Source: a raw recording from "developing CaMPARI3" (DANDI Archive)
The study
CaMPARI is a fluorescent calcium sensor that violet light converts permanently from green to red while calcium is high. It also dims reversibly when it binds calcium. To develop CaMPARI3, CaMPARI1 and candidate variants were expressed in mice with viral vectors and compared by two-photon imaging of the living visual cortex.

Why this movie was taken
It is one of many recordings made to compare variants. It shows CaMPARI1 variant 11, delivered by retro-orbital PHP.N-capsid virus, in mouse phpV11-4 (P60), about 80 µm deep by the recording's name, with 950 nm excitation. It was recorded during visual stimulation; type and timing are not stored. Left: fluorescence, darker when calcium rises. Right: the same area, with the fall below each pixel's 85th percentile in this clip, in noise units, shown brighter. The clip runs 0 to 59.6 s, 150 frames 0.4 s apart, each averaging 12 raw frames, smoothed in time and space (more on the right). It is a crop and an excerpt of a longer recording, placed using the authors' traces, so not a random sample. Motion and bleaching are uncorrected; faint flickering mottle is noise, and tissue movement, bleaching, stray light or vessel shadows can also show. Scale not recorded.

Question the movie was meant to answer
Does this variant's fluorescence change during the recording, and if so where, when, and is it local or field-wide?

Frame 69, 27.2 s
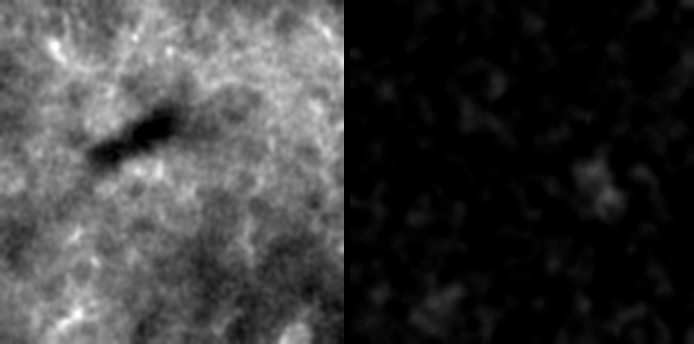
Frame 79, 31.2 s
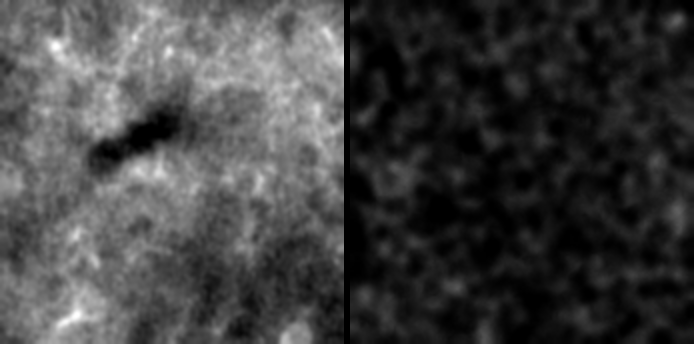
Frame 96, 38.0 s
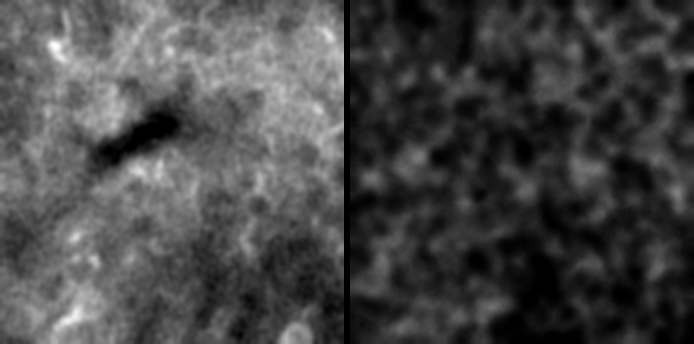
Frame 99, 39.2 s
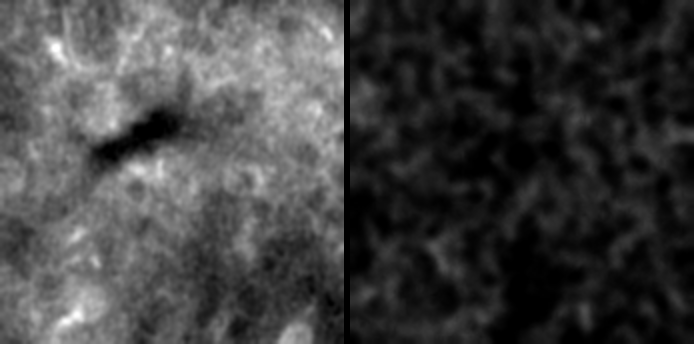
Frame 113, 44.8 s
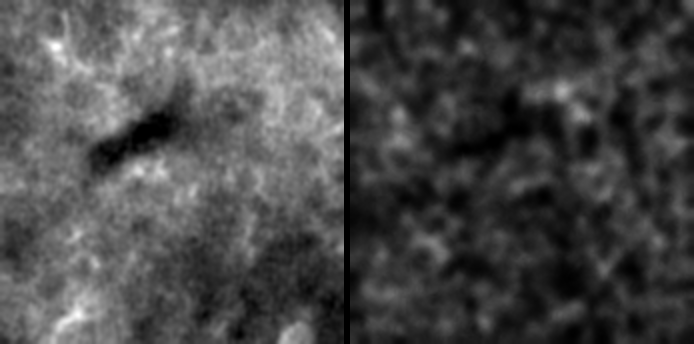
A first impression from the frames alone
One soma dims three times with unequal size and a changing footprint. Frames: the same soma-sized area dims near 25.2, 36.8 and 47.2 s (notes: about 20%, 8% and 11% below surroundings) and recovers each time. The first footprint is a nearly full disc. At 37.2 s it is a wedge weighted to the upper soma, and at 46.8 to 47.6 s it is two-lobed, reaching to the upper right. A faint extension to the right also appears at 25.2 s. Established: calcium-bound CaMPARI is dimmer, and spikes load the soma with calcium. Inference: graded bursts, with the lobe a proximal dendrite or the partial footprints a sign of calcium confined to one side of the soma. A filled disc in a cell whose nucleus seems poor in sensor could also be blur from optics and smoothing.

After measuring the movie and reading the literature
One neuron dims three times, shape change unproven
One cell body in mouse visual cortex briefly dims three times, by about 21, 9 and 12 percent, as expected for a sensor that darkens when calcium rises, but its apparent change of shape between events is no more than noise would give if the weaker events were faint copies of the first.

What could not be tested comes first: there is no stimulus log, electrical recording or unsmoothed raw data, so spikes, bursts and visual drive remain inference.

One ring-shaped cell body right of and below the dark vessel dims three times and recovers three times. Against its surroundings it falls 20.6% at 25.6 s, 8.8% at 36.8 s and 11.5% at 47.2 s, for about 2 s each. None of 1,157 equal areas elsewhere fell below 5.5% at any time. The cell did not move sideways enough to matter: shifts were about a quarter of a pixel, which changes it by well under 1%. Focus looks steady, except that surround contrast is slightly low at the second event. CaMPARI dims when calcium rises (PMC9871923), so three calcium rises of unequal size is the natural reading.

The claim that the footprint changes from disc to wedge to two lobes is not established in either comparison. Scaling the first event by 0.46 and 0.53 reproduces the other two, with leftovers no larger than empty tissue gives at the same moments. With noise in all events counted, the second event's shape is unremarkable (P 0.51-0.86). The third is slightly wider and further right (P 0.017-0.056), but across the ten tests the chance of something this extreme is 0.14. The test can see gross changes: artificial top-only events were flagged 99-100% of the time and left-only ones 75-92%. Changes of half that strength were flagged only 32-68%, so subtle ones are not ruled out.

Evidence against a constant shape deserves a plain statement. A direct test of the right-hand lobe in the third event gives 2.8% extra dimming (P 0.036), and the right interior is not detectably dimmed in the second (P 0.16). Yet the upper-right lobe dims in all three events, so it is not peculiar to one. The faint far-right extension in the first event is not confirmed (P 0.11).

Averaging and smoothing can fill a ring; display clipping sharpens the first event while the weaker ones sit near threshold. The excerpt was chosen for its clearest dip, so its size is not typical. In five other movies, one cell shows several unequal dips, and none of nine later events departs from a scaled copy, though those are weak.

No CaMPARI3 paper could be found. The nearest known work, PMC9871923, already reports V1 neurons dimming by about this much during gratings. The solid part here is ordinary sensor behaviour; the new part is unproven.

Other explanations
1. An overlapping neurite or neighbour on the right adds signal in E3. For: lobe excess -2.8%, P 0.036; a second cell (y45 x107) dips at 45.6 s and the field at 46.8 s. Against: 1 event, family-wise P 0.14; the lobe also dims in E1 and E2. About 13%.
2. Calcium confined to part of the soma, or a proximal dendrite of this cell. For: right interior not detected in E2 (P 0.16). Against: no E2 shape statistic departs from the scaled copy (P 0.51-0.86); a wholly top-only event of that size would be flagged 99% of the time. A half-strength version is not excluded. The right bar dims less than the left rim in all 3 events, a fixed difference and perhaps a separate structure. About 7%.
3. Movement or focus. Lateral shift too small by a factor of more than ten. Slightly low surround contrast at E2 leaves a small focus effect possible there. About 3%.
4. Field-wide dimming (neuropil, blood, illumination). Removed by field and ring normalisation; may contribute to the marginal 20.8 s dip. About 2%.
5. Bleaching or light-driven conversion. Excluded by recovery in 3 of 3. Under 1%.
6. Processing. Averaging 12 frames and smoothing can round and fill a ring, and the clip was chosen to include the clearest dip, so the size of E1 is not typical. None of these would make a local 9-21% dip; together with display clipping they can make the wedge and lobes.

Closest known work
Nearest, PMC9871923 (opened, passages and results read): CaMPARI1 versus CaMPARI2 in mouse V1, 950 nm two-photon, drifting gratings; some neurons dim during stimulation (text for Figure 4), median peak response -0.105 for CaMPARI1. Same: reversible dimming of single V1 cells of similar size. Differs: established sensors, local AAV injection into V1, whole-cell signals only. Left as new: only the variant and the within-soma shape question, which is not established here.
PMC6202339 (opened, passages): CaMPARI2; Figure 4b caption describes fluorescence changes of example V1 cells. Differs: other sensor, no within-soma shape in the passages read.
PMC10570384 (opened, passages): photoconversion snapshots; mentions CaMPARI's dynamic recording.
PMC1950097 (opened, passages): calcium crosses between cytosol and nucleus without measurable delay in hippocampal neurons; relevant to a filled disc. Differs: uncaging, Fluo-4.
PMC6664352 (opened, passages): review; spikes raise somatic calcium, and one imaged compartment seldom identifies the event.
PMC6974354 (not opened, abstract): soma, trunk and tuft coupling in V1 layer 5.
No report of one-sided somatic calcium changing between events turned up in two searches.

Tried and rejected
A check failed (missing module), rerun as a check. Whole-frame phase correlation gave shifts of at most 0.06 px and was not trusted; replaced by local registration with injected shifts. Areas at half maximum of 133, 157 and 215 px suggest growth, but scaled-copy nulls span about 88-212 px, so only E3 is at the edge. The first shape test left out noise in the E1 template; repeated with it included and corrected for ten tests, which weakened E3 from P 0.008-0.02 to a family-wise 0.14. A lower-right or right-hand tail after E1 (lobe near -6% at frames 68-70 as the core recovers) was seen once, has no matched null, and is not claimed. Stimulus locking: field minima fall roughly 4-8 s apart with a spectral peak at 8.6 s (26% of power), but there is no log and the soma events do not follow it evenly; not claimed.

